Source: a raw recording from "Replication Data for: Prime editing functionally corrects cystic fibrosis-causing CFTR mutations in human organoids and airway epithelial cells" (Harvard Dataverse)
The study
The authors apply prime editing to cystic fibrosis-causing CFTR mutations in human organoids and airway epithelial cells and test CFTR function. In the forskolin-induced swelling assay, forskolin raises cAMP, which activates functional CFTR channels and drives fluid into the organoid lumen.

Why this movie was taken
It is one of many well positions deposited as example and training data for the authors' organoid-analysis software, DETECTOR, and was not chosen for what it shows. It films living rectal organoids from a donor with cystic fibrosis (line 242-CF; CFTR N1303K, inferred from file names). Whether they were edited, and the well's treatment, are unknown. Grey is low-magnification transmitted light (inferred), with no fluorescent marker; single panel, one focal plane, 512 x 512 px, pixel size unknown. The 4 frames cover time points 1 to 4 of a recording numbered 0 to 6, so time point 0 is absent. Frame 3 was not deposited; a black frame is missing data. There are no timestamps; a 10 min step is inferred (about 10 to 40 min). Forskolin dose and addition time are not recorded; it is normally added at the start. Frames are not registered, so whole-field shifts may occur.

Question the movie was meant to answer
Do the organoids change in size or shape over the recorded part of the assay, and if so, which ones and by how much?

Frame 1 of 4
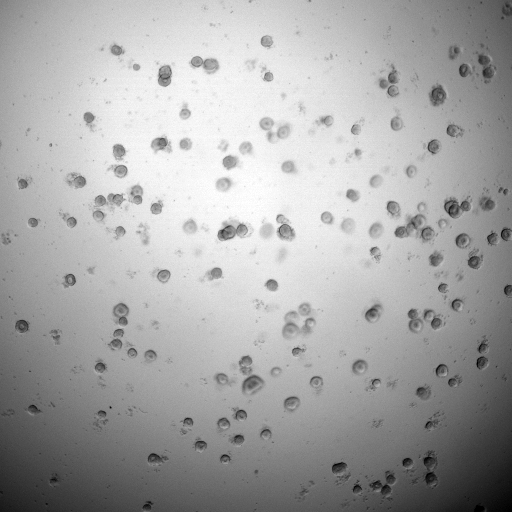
These rectal organoids are closed balls of epithelium, grown from a donor with cystic fibrosis and normally embedded in a matrix gel. Their apical membranes face a sealed central lumen. Forskolin activates adenylyl cyclase, cAMP rises, and protein kinase A phosphorylates CFTR in the apical membrane. If the channel works, chloride and bicarbonate enter the lumen, sodium and water follow, and the trapped fluid inflates the ball and stretches its wall. From other work, N1303K lies in CFTR's second nucleotide-binding domain and impairs both processing and gating, and organoids pairing it with a null allele did not swell with forskolin alone (PMC10931982). Swelling here would therefore point to residual function from the unknown second allele, or to function restored by editing or drugs.

At about 10 min, most organoids are small, compact and round, with a thick wall and only a small central ring or paler spot where a lumen probably lies. None is a thin-walled, fluid-filled cyst. One oval organoid toward the left side of the well already has a clear pale lumen inside a thick wall. The largest single organoid, in the lower middle, is flattened along one side and has a dark core, which may be folded epithelium or packed luminal material and not an open lumen. Granular clumps beside many organoids are probably shed or dead cells. Several organoids lie out of focus at other depths, so their outlines are poor measures of size. Because time point 0 is absent, this frame is a working reference, and any earlier swelling is unseen.

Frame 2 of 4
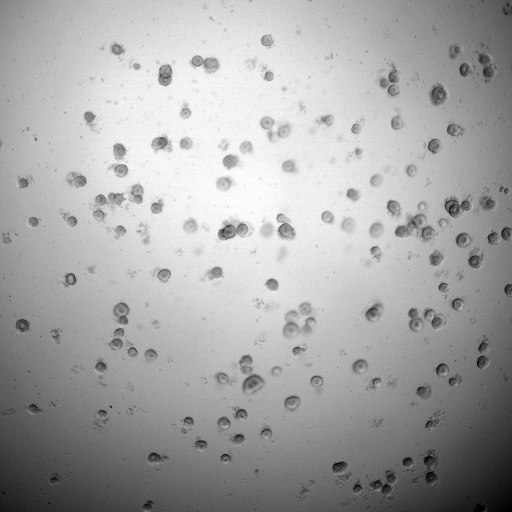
Almost all the epithelia hold their volume over this interval, so net fluid secretion into most lumens is either absent or very small. Of about 90 organoids and touching groups, 88 keep their diameter to within 2%, with the same thick walls and small central rings. The largest, flat-sided organoid keeps its outline and dark core, and touching neighbours have not been pushed further together. The whole population moves slightly together, which is stage drift and not organoid movement.

One organoid behaves differently. The oval one toward the left opens its lumen by roughly a third in cross-section while its outer diameter grows only 1 to 2%, so its wall thins a little. This fits slow fluid entry filling the lumen before the ball widens, although so small a lumen can be measured only roughly.

In other work, repaired CFTR organoids swell within the hour after forskolin, while unrepaired clones do not respond (PMC8356249). The lack of expansion across the population fits weak N1303K function, where cAMP may rise but too little chloride crosses the apical membrane to draw in water. It could also mean that forskolin was absent, or that it is still too early.

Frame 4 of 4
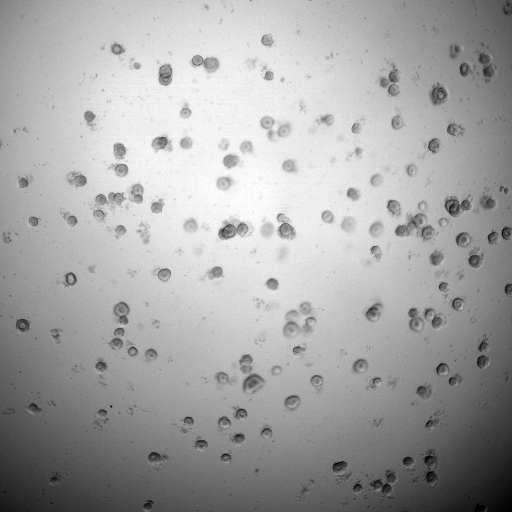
Most epithelia still hold their volume at about 40 min, so net fluid secretion remains undetectable in nearly the whole population. Of about 90 organoids and touching groups, 85 stay within 2% of their diameter at about 10 min, and touching pairs have not been pushed further together. No organoid becomes a thin-walled cyst, and none visibly collapses or bursts. The largest, flat-sided organoid changes neither its outline nor its dark core.

A few organoids do grow. The oval one toward the left now has a wide, pale lumen, nearly double its cross-section at about 10 min. Its outer diameter is about 4 to 7% greater, or roughly 9 to 15% in outer cross-section, so fluid is probably accumulating inside it. Three other organoids in good focus appear 2 to 4% wider, close to the limit of what can be measured. A focus change across the well is unlikely, since other organoids neither sharpen nor widen, but a small tilt or depth change in one organoid cannot be excluded.

The general lack of swelling makes strong CFTR-driven secretion across the well unlikely if forskolin was present, and fits little-corrected N1303K. In other prime-editing work on F508del organoids, forskolin swelled a single organoid in the transfected culture (PMC8356249), so isolated responders are a known pattern of inefficient correction. The growth here is small and cannot identify the treatment. Swelling before the first frame is unseen.

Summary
Rectal organoids are sealed epithelial balls. In them, cAMP-activated CFTR moves chloride and bicarbonate into the lumen, and water follows. A functional channel should therefore inflate the lumen, thin the wall and widen the organoid. At about 10 min, these CF organoids were mostly small, compact and thick-walled, with narrow lumens. At about 20 and 40 min, nearly all kept the same outer size, and touching neighbours were not pushed together. No organoid became a thin-walled cyst, and none visibly burst or collapsed.

One oval organoid toward the left was the clear exception. Its lumen opened by roughly a third in cross-section by about 20 min and had nearly doubled by about 40 min, with a thinner wall and a modest gain in outer size. This probably reflects fluid entry. The largest, flat-sided organoid did not change. If forskolin was present, the population fits weak N1303K function, but the treatment is unknown.

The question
Largely answered for this window. From about 10 to 40 min, 85 of about 90 organoids and touching groups kept their diameter to within 2%, and the median change was zero. The oval organoid grew most, by about 4 to 7% in diameter or roughly 9 to 15% in outer cross-section. Three others in good focus gained about 2 to 4%, near the measuring limit, and one apparent gain in a blurred organoid is not reliable. None shrank by more than 2%. The movie rules out strong well-wide swelling in this window. It does not rule out earlier or later swelling, or show whether editing or forskolin was involved.

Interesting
First, one organoid clearly opens its lumen while most do not. In another position of the same line and experiment, one organoid swelled from thick-walled to a wide, thin-walled cyst by about 50 min, among many that barely changed, so strong swelling is possible in this line, although that well's treatment is also unknown. After prime editing of F508del organoids in other work, forskolin swelled a single organoid in the transfected culture, and unrepaired clones did not respond (PMC8356249). The oval organoid could be a partly corrected clone, one with more residual function, or one that shifted in depth. Confidence is moderate that it grew and low for the cause. Z-stacks with forskolin and a CFTR inhibitor, then genotyping of individual organoids, would separate these.

Second, most lumens are already narrow at the first frame. In other work, healthy organoids often have large fluid-filled lumens without forskolin, and lumen area separates them from CF organoids (PMC12286166), so this may show low baseline secretion. Young age or small size could also explain it. Confidence is moderate for the appearance and low for the cause. Age-matched corrected and healthy organoids would test it.

Third, granular clumps lie beside many organoids, with little change over 30 min. They are probably shed or dead cells left from earlier culture or handling, and ongoing cell loss might weaken the epithelial seal. Confidence is low. Viability dyes and a luminal dextran leak test, compared with swelling, would show whether it matters.

